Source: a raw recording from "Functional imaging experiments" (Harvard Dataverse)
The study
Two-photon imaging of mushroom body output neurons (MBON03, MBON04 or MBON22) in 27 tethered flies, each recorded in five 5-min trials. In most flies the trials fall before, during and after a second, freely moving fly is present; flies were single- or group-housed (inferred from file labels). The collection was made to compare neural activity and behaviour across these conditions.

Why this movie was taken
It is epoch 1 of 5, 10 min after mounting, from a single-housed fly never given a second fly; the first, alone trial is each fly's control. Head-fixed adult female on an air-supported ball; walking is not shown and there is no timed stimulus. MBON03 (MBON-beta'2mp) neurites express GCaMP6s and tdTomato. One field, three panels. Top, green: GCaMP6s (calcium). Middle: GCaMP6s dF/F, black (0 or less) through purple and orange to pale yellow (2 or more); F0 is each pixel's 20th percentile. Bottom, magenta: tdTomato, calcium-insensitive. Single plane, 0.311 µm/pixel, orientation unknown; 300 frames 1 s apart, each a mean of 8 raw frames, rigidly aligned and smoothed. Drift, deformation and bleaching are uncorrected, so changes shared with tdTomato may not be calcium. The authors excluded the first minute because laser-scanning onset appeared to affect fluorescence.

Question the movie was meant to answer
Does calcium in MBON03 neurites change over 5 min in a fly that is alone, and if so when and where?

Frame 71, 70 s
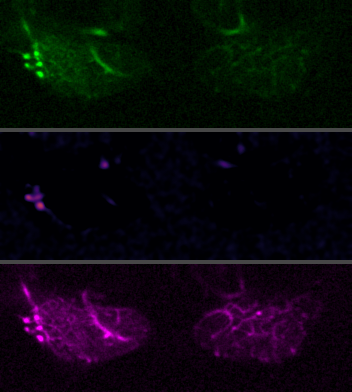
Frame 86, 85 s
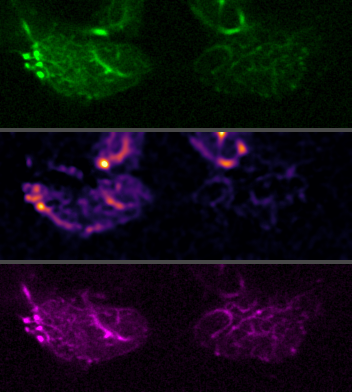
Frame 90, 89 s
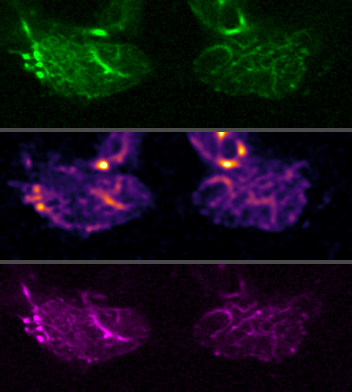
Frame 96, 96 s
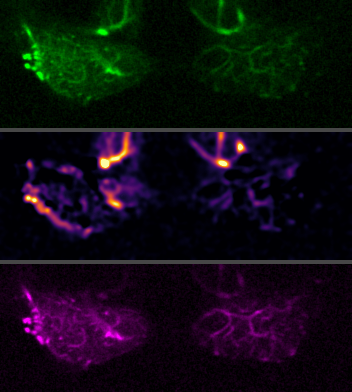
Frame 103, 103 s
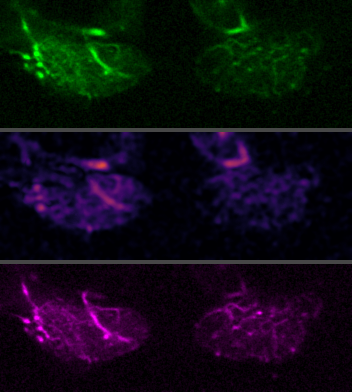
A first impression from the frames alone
State-like exit from a silence shared by all compartments, not tied to brain position. Seen: from about 57 to 82 s GCaMP6s dF/F is near zero in essentially every labelled compartment, even though tdTomato shows the brain moving between positions (59, 68, 70, 76 s). At 70 s the brain reaches nearly the position it has at 85 s, yet only the cluster and small spots show signal at 70 s, while at 85 s the rim, meshwork, hook and outer neurites are bright. Afterwards the signal mostly stays above the silent level (103, 112, 120 s) and returns near rest only at intervals. The notes put GCaMP6s at matched tdTomato positions 1.5 to 2 times its quiet level. Inference: MBON03 may switch between a quiet and an active regime lasting tens of seconds, for example rest versus arousal or a change in dopamine tone, rather than fluctuating around one mean. Settling after laser onset is an alternative, but the notes report similar silences late in two of this fly's other trials.

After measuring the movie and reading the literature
Memory-output neurons dim together, then recover faster
In one lone fly, in four of five recordings, calcium on both sides in a memory-output neuron type (MBON03) sank for up to about 80 seconds and on the left always rose back faster than it had fallen, but whether this is a switch between two states or just slow fluctuation, and what causes it, is not known.

What is missing comes first. The claim of a rest-arousal switch needs ball motion and other flies; neither was available, and all five recordings are one fly. The tests of two regimes that could be run came out mostly against it.

MBON03 carries output from the beta'2mp zone of the mushroom body, and activating drivers that include it promotes wakefulness. The first reader saw a spell with every branch dark, then an exit not tied to brain position.

The spell is real in the main movie. From 57 to 82 s the GCaMP6s/tdTomato ratio is about half its later value in mesh and hook, with tdTomato steady. At matched tdTomato images it is 1.5-1.7 times lower in mesh, hook and outer neurites and 1.36 in the cluster; almost every pixel agrees. The 70 s argument holds against later frames, but less against 24-27 s, when the right mesh was already low. 'Silence' is too strong: F0 comes partly from the spell, and the low begins near 32 s after a descent from scan onset.

Eight low spells occur in 4 of 5 epochs, none in epoch 5. Laser settling cannot explain the late ones. Position-independence is clear in epochs 1 and 2 and marginal in 3 and 4, where matched fold barely exceeds random windows.

The firmest feature is asymmetry: recovery is steeper than descent in 7 of 7 visible exits on the left and 5 of 7 on the right. Sides are not always simultaneous; the right leads by a few seconds in epochs 3 and 4.

Two regimes are doubtful. Left-mesh amplitudes are bimodal beyond surrogates in 4 epochs, right-mesh in epoch 1 are not. The lulls are no deeper than one-process surrogates give (p 0.105-0.95), and a switching model wins everywhere, even in epoch 5, only with states of about 3-20 s. One slow, skewed fluctuation with a floor suffices.

Processing could not readily create the spells: frames are 8-frame means, aligned and smoothed, with gamma and about 0.1% clipping, no repeated frames, and the tdTomato channel treated identically is flat. Averaging could blur onsets below a second; F0 scaling exaggerates the darkness. The spells were selected as lowest windows, which inflates fold; the surrogates address this.

Cause is untested. Mushroom-body dopamine neurons follow walking or flailing and much of the brain follows running over seconds to a minute, so behavioural state is plausible, but tdTomato jerks do not show stillness in lulls. The nearest opened paper is PMC5732226. The source paper was not found.

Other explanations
1. One slow, skewed process with a floor: not excluded and favoured over two regimes. About 75-80%.
2. Focus or position change: rejected in epoch 1, where the matched fold of 1.59 exceeds the 95th percentile of random windows (1.42), and in epoch 2 (1.49 vs 1.25). Weak in epochs 3 and 4 (1.22 vs 1.21; 1.22 vs 1.18), where red shape also predicts G/R (blocked R2 0.61-0.69). About 3% in epoch 1, about 20% as a large part of epochs 3-4.
3. Settling after laser onset: likely contributes to the epoch 1 descent, continuous from scan start (50%). Cannot explain later spells in epochs 2-4, nor the recovery at 83-85 s. As sole cause of the epoch 1 low about 10%.
4. Laser power, gain, bleaching: tdTomato stable, fold differs by region. About 1%.
5. Green leaking into red (slope 0.06-0.19) would shrink the effect.
6. Network fluctuation unrelated to movement, or unrecorded sensory events at each exit: untested, about 35%.
7. Sleep: spells far shorter than the usual 5-min criterion (established knowledge); unlikely.

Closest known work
Nearest opened: PMC5732226, review: spontaneous mushroom-body dopamine-neuron activity follows walking or flailing (gamma2alpha'1 and gamma3 up, gamma4 and gamma5 down). Same: spontaneous, possibly state-linked activity in this circuit. Differs: dopamine neurons; movement unseen here. Left as new: the slow-fall, faster-rise shape shared by both MBON03 sides, in one fly.
PMC10495430 (opened): brainwide imaging; most neurons track running or quiescence, 31% with time constants above 20 s. Same timescale; MBON03 not singled out in passages read.
PMC10168698 (opened): global rise with walking, walk-correlated components in and around the mushroom body; no MBON03 trace in passages read.
PMC4273436 (opened): activating drivers including MBON-beta'2mp promotes wakefulness; no ongoing recording in passages read.
PMC4637407 (opened): PAM dopamine neurons excite the gamma5beta'2a/beta'2mp/bilateral group; a possible mechanism only.
PMC4416108 (opened): M4/M6 odour responses; only an odour baseline window found.
PMC6395010 (abstract only): global increase with walking, strong in dopamine neurons.

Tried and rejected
Two regimes of tens of seconds: Gaussian mixtures favour two components in left mesh of epochs 1-4 (BIC gain 169, 46, 56, 17), -11 in epoch 5, but treat correlated frames as independent; with autocorrelation modelled the states last only about 3-20 s, and lull depth is within surrogates. Simultaneous exit: left-right gap is 0-1 s in epochs 1-2, but the right leads by about 4 s in epoch 3 and 2 s in epoch 4. Faster exit than entry: fails in the right mesh for 2 of 7 spells (epoch 3: 120-140 and 162-241 s). Fast fluctuation is smaller when quiet in 4 of 4 epochs, but low signal alone could do this. Movement proxies: reflected-edge shift mostly 0-2 px, at detection floor; tdTomato frame-to-frame jerks are more frequent in quiet in epochs 1-2, less in 3-4, so no support for stillness during lulls. Top-left outer ROI dropped: tiny tdTomato denominator (0.016-0.023). Epoch 3 entry times scatter 163-226 s. Levels are not comparable between epochs because contrast is set per movie.

